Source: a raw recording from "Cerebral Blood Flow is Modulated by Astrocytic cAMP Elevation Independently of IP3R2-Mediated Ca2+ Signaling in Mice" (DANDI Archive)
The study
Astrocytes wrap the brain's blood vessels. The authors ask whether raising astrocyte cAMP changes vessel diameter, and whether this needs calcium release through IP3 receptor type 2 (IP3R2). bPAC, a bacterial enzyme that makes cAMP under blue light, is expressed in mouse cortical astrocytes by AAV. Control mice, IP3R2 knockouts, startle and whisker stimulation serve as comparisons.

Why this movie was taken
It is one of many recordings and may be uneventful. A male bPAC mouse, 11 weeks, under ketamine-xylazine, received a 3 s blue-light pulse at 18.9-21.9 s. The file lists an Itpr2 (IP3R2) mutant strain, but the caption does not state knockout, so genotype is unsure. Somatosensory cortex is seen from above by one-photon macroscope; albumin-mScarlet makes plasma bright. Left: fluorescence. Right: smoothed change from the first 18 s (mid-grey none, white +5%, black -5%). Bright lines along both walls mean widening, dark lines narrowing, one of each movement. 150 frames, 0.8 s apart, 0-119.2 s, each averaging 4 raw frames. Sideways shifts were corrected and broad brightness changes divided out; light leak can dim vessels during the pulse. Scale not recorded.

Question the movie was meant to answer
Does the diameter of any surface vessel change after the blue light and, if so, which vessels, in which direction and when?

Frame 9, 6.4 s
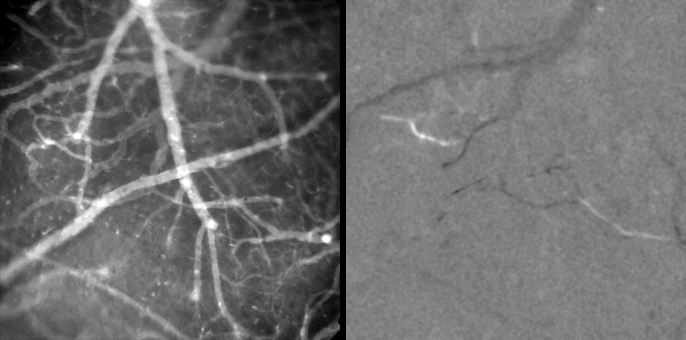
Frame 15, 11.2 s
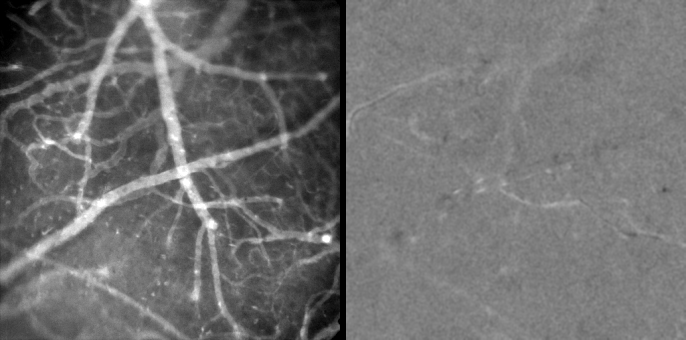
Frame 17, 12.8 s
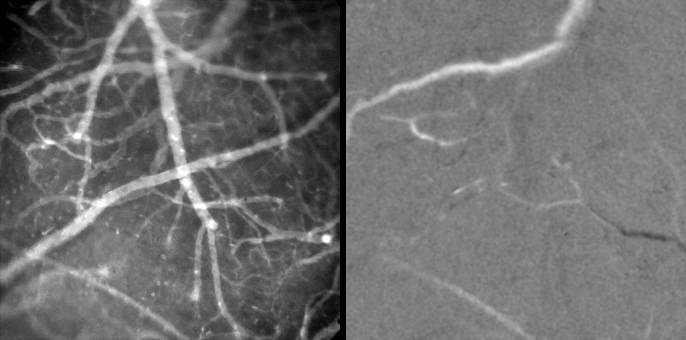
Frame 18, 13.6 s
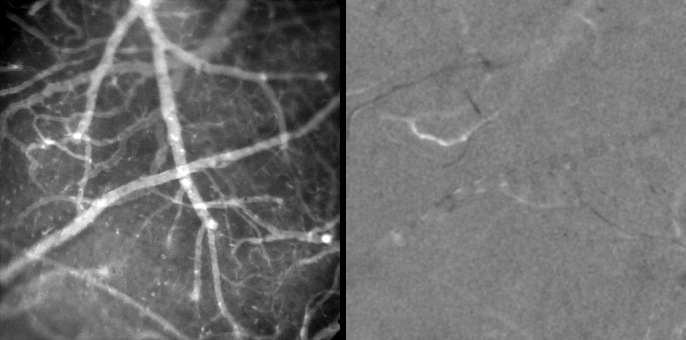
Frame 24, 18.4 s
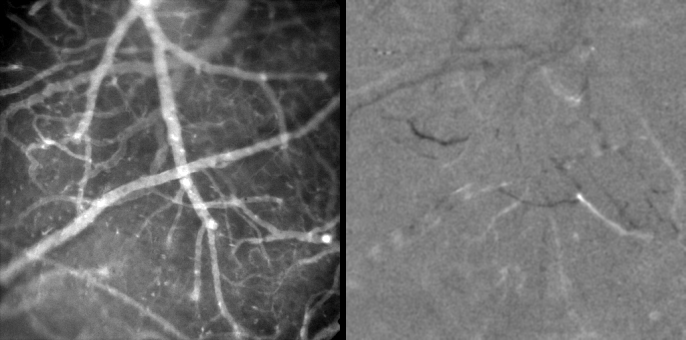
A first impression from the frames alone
Two venules sharing an outlet swap plasma-rich and red-cell-rich blood in antiphase. Seen repeatedly: when the curved venule is bright its partner is dark (6.4, 26.4, 33.6, 46.4-50.4, 65.6, 74.4 s), and when it is dark the partner is often bright (16.8, 38.4, 55.2, 77.6, 84.8 s). Independent inputs should also often match. Established: red cells divide unevenly at capillary bifurcations, and models of microvascular networks can show self-sustained haematocrit oscillations. Inference: the two venules may drain capillaries fed by a common upstream fork that switches its red-cell share. It occurs before the light, so it is probably intrinsic.

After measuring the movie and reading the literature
Two brain venules trade red cells and plasma
In an anaesthetised mouse, two small surface veins that join downstream keep alternating: when one brightens with what is probably plasma-rich blood, the other darkens, as if an unseen fork upstream kept changing where the red cells go.

What could not be tested comes first: red cells were not labelled, blood speed was not measured, and the vessels upstream were not traced. The alternation is seen; its cause is inferred.

Two small venules at the left of the field carry blood whose plasma brightness alternates. In the main movie B was in the opposite state in 22 of 25 turning points of the A-side inlet, and in 29 of 31 in a second recording of the same field. The curved venule and B correlate at -0.90, with none of 5000 surrogates as extreme, and already at -0.88 before the light, so the stimulus is not needed.

The match improves upstream: at the two inlets, 78 px apart, r is -0.95 with no lag. Along A the signal travels towards the outlet, where an A lane with a delay runs beside a B lane without one. The antiphase therefore exists before the shared outlet. A's inlet also supplies an upper venule that brightens with A.

Artefact is unlikely. Nearby tissue varies by 0.1% and lumens by 0.8-1.9%, and subtracting background changes nothing. One-photon overlap can blur widths, and frame averaging hides fast events, but neither makes separate lumens alternate. Against a tidy picture: three dark events had no opposite partner; width results at the inlet disagree between recordings; some outlet-edge lags are inconsistent; B's flow direction is unresolved.

Beyond this mouse, one of four other animals, a control, has a weaker converging pair (-0.69; 37 of 39 events), chosen after a search; three show none accepted. I claim no wider group.

Bright blood is most simply plasma-rich. Independent sources should not mirror each other, so a shared upstream source divided in shifting proportions is the best explanation (about 60%). Opposite flow changes in two territories remain possible (about 25%). The obvious fork, a thin loop, fails because its correlation changes sign between recordings, and the rhythm is irregular.

The record asks only about diameter; the paper was not available. The nearest paper opened, PMC9270315, models haematocrit oscillations from unequal splitting. What is left as new is the direct antiphase in two cortical venules. Older in vivo work could not be read. Red-cell labelling with speed in both venules and two-photon tracing would decide.

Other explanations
1) Opposite changes of flow in two territories, with haematocrit following (about 25%). For: gives the same antiphase; speed not measured. Against: antiphase already exists at inlets 78 px apart; arteriole widths show only |r| up to 0.29 in the main movie and 0.41 in the repeat, at inconsistent vessels and lags. Not excluded.
2) Lane-shifting at the confluence only (under 5%): explains the outlet, not the inlets.
3) Diameter change (about 4%): A narrows when bright; the inlet's width result is inconsistent between recordings.
4) Artefact (about 3%). Projection/excerpting: one-photon images superimpose depths, so vessel overlap can blur widths and lanes but cannot make two separate lumens alternate. Averaging 4 raw frames hides anything faster than 0.8 s and blurs lag; breathing or heartbeat could alias to slow beats, but other veins show |r| 0.14 or less. Normalisation residue is about 0.1%. No repeated frames. The excerpt (raw frames 231-830 of 1600) could only misstate persistence.
5) Independent inputs by coincidence (below 1%): surrogates never approach it and it repeats.
6) Light/cAMP (about 1%): r = -0.88 before the pulse.

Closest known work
Nearest opened: PMC9270315 (passages), models in which unequal red-cell splitting yields self-sustained flow/haematocrit oscillations; it cites in vivo (Kimura 1996, tumour), in vitro (Forouzan 2012) and model (Kiani 1994) oscillations. Same: proposed cause. Left as new: direct antiphase between two venules in living cortex, with a measured correlation and a repeat.
PMC6750893 (opened, passages): simulated cortical networks; velocity fluctuations follow red-cell distribution, and knowledge of temporal fluctuations 'remains limited'. Differs: time-averaged, no venule pair.
PMC7571285 (opened, passages): artificial networks; changing one branch redistributes haematocrit. Differs: imposed, in vitro.
PMC6941945 and PMC5114676 (not opened; abstracts): phase separation in vitro.
PMC10487464 (opened with keywords): related astrocyte blood-flow study; only a reference-list hit.
PMC4976754: not in the collection. Kiani 1994, Kimura 1996 and Forouzan 2012 were not readable, so novelty is limited to what I could search.

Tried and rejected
Thin loop vessel as the shared fork: correlation changes sign between recordings. Arteriolar vasomotion as driver: weak and inconsistent. Regular oscillator: 0.05 and 0.142 Hz bins hold modest power. Normalisation artefact: background-subtracted result unchanged. Widening as cause of A: rejected by profiles; inlet widths inconsistent. Outlet preceding B: mostly resolved by a two-lane fit. B flow direction: unresolved. rec_16130174 pair at r = -0.80: an isolated small vessel with a tissue patch, not counted.

